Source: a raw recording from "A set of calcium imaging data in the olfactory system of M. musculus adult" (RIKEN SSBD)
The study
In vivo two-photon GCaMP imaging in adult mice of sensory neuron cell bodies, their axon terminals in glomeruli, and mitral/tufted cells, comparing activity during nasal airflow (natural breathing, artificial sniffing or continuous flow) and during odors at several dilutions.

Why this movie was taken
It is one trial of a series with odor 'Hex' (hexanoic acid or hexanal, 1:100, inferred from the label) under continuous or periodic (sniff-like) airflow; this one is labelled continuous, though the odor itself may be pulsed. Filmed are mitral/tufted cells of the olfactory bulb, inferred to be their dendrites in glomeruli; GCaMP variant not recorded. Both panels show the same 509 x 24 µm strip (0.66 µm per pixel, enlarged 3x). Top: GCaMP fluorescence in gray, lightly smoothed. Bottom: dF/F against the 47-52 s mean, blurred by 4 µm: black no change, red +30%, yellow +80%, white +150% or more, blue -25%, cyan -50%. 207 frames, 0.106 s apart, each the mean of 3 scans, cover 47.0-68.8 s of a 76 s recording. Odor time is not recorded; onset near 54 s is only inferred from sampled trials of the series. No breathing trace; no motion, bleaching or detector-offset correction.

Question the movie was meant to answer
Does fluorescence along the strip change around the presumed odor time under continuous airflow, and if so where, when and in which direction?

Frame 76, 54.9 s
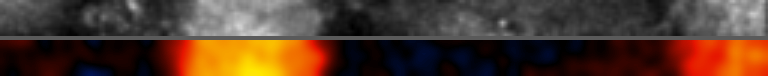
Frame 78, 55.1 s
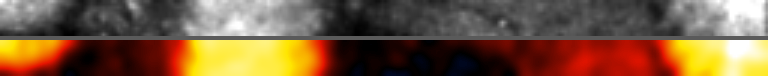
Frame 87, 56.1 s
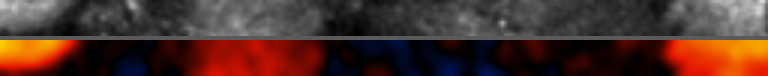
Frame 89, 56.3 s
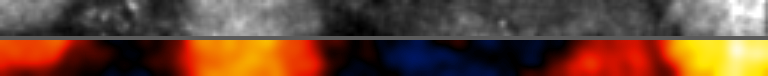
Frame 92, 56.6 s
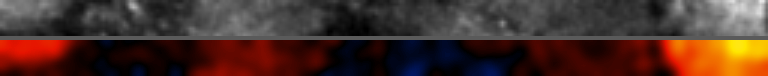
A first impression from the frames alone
The rhythmic glomeruli seem to lose a tonic pedestal while each pulse still adds a similar calcium step; the post-odor suppression may be that pedestal already below rest. Readings in the notes show the first tuft's crests falling from about +93% to +40-45%, which looks like weakening. Its troughs fall just as far: about +65% at 55.5 s, +20% at 56.1 s, +10-15% at 56.6 s, near baseline by 59.6 s and about -5% at 59.7 s. After the large first rise, the trough-to-crest step therefore does not shrink (roughly 15, 30, 30, then 40-45 points). The far-end tuft keeps steps of about 50-70 points while its floor slides from about +40% to +25%. When the pulses stop, the first tuft goes smoothly to about -20%. One reading is that phasic gain is preserved while a slow negative process (sensory adaptation, presynaptic GABA-B inhibition or loss of airflow-sustained firing) builds from the first second of odor and is only unmasked at the end. This recasts adaptation of the crests as subtraction rather than loss of gain.

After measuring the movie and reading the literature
After odor, two glomeruli lose their airflow rhythm
In one of three pulsing glomeruli of the mouse olfactory bulb, calcium under steady airflow falls back to about rest between odor pulses while each later pulse still adds an equal step, and under sniff-like airflow two glomeruli that dim after the odor also lose much of their airflow rhythm.

The formal test proposed by the first reader failed: a pedestal fitted during the odor predicts the post-odor level of the first tuft roughly, but also predicts a pedestal in the weak neighbor, which has none. What remains rests on simpler measurements in one strip, probably one animal.

The tufts are probably mitral and tufted cell dendrites in glomeruli, answering ten odor pulses about 0.6 s apart. In the first tuft the numbers given are right: crests fall from 96 to 39%, troughs from 67 to about -4%, and from the third pulse the step does not shrink. This holds in 2 of 2 steady-flow movies and for every calcium decay constant tried. Simulated frame averaging produces neither a flat step from falling gain nor a false pedestal.

It holds in 1 of 3 pulsing tufts only. The far tuft loses about 2% of its step per pulse, and the weak neighbor has no sinking trough. Under periodic flow the first tuft's own step collapses in 2 of 2 movies. Adaptation as subtraction instead of gain loss is therefore not a general rule here; both occur. Nor was the large early level a pedestal: deconvolved, the first response is more than twice the later ones.

Is the pedestal below rest during the odor? Under steady flow, raw troughs barely pass rest, in 1 and 2 of 9 pulses, and in none after subtracting the silent middle region; that part depends on deconvolution. Under periodic flow it is direct: troughs lie below every pre-odor minimum in 6 of 9 pulses in both movies, and the level runs on into the post-odor suppression.

The periodic trials also suggest what is lost. The first tuft's airflow rhythm falls from 8-9% to 1-2%, and the far tuft's falls and returns with its baseline, while the middle region keeps its rhythm. All 9 suppressed segments in each movie lose at least 41% of it; 1 of 13 and 2 of 16 other segments do. Loss of airflow-sustained drive is a reasonable inference. Its cause, whether sensory adaptation, local inhibition or after-hyperpolarization, is untested.

The nearest work opened, on glutamate input to these dendrites, already reports tonic and phasic parts, adaptation, and suppression below baseline; airflow-dependent resting activity is also known. The joint loss and return of baseline and airflow rhythm was not found in the papers reached. The source paper, whose Figure 8/S8 probably plots these trials, could not be read.

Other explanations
1. Linear summation of decaying calcium with unchanged rest. FOR: raw continuous-flow troughs end near rest, not clearly below. AGAINST: a zero-pedestal fit has rms 4.2-4.7 against 2.0-2.3 and misses the post-odor level by 18 points rms; summation from a fixed rest gives deconvolved troughs of -0.2 to +2 in simulation, not -20; periodic troughs are below rest. 10% as sole cause.
2. Loss of phasic gain alone. FOR: far tuft, left-edge tuft, T1 in periodic flow, and the first two pulses of T1. AGAINST: T1 from pulse 3 in continuous flow; simulated falling gain gives -3 to -4% per pulse, T1 gives about 0 to +2. Alone 15%; as part of the picture near certain.
3. Suppression starts only after the last pulse. Excluded for T1 in periodic flow. In continuous flow partly open: with tau 0.1 s the late trough is only -7 against -20 afterwards. 5% overall.
4. Bleaching, drift, focus, global inhibition. AGAINST: local to two tufts, sub-pixel motion, far tuft recovers. Small dips of the middle (-2 to -4%) and the left edge (up to -6%) allow a minor global part. 3%.
5. Mechanism, a guess without test: sensory-neuron adaptation 50%, presynaptic or periglomerular inhibition 30%, mitral/tufted after-hyperpolarization 20%. The strong left-edge responder has little suppression, against an effect that simply scales with excitation.

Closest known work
Nearest: PMC8059884 (opened passages). Glutamate input to mitral/tufted dendrites has tonic and phasic parts, adapts or is suppressed over inhalations, and suppressed calcium usually goes with glutamate below baseline. Left as new: a flat pulse step on a sinking trough in one tuft, and joint loss and return of baseline and airflow locking in two tufts.
PMC8474650 (opened passages): bulb output declines over repeated odors more than input; some glomeruli switch from excitation to suppression. No step/pedestal split, no airflow locking.
PMC13116878 (opened passages): resting glomerular activity depends on airflow and differs by glomerulus. Steady state only.
PMC3610170 (opened passages): constant sniff kernel fails, amplitude falls with sniff number, i.e. gain loss.
PMC5719977 (opened passages): mitral cells adapt to continuous odor.
PMC4585128 (abstract only): habituation reflects reduced peripheral input.

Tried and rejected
TEST THAT FAILED: constant pulses plus slow pedestal fitted before the last crest, then used to predict the post-odor trace. For T1 it predicts -22.7 to -30 (observed about -20), but it also predicts -5 to -23 for the weak neighbor, which shows +2. Not specific, so not used as support.
TESTS THAT COULD NOT BE RUN: 1- or 3-pulse trials, axon-terminal imaging of the same glomeruli, drug or genetic block, further animals, breathing trace.
REJECTED: the early +65% trough as a tonic pedestal; it is the tail of a long first response fused with the second pulse.
CAVEATS: deconvolved trough values depend on tau, and tau from the last pulse makes the late level partly circular; picking minima adds about -5 at rest. Only trends are used.
AVERAGING: simulated 3-scan means at five sampling phases give step slopes of -0.5 to +0.3% per pulse for flat pulses and no false pedestal (-0.1 to +2), so sampling does not make the effect. Detector offset is not subtracted, so percentages are not absolute; the excerpt ends at 68.8 s, so full recovery of T1 is not seen. Searches ran out.

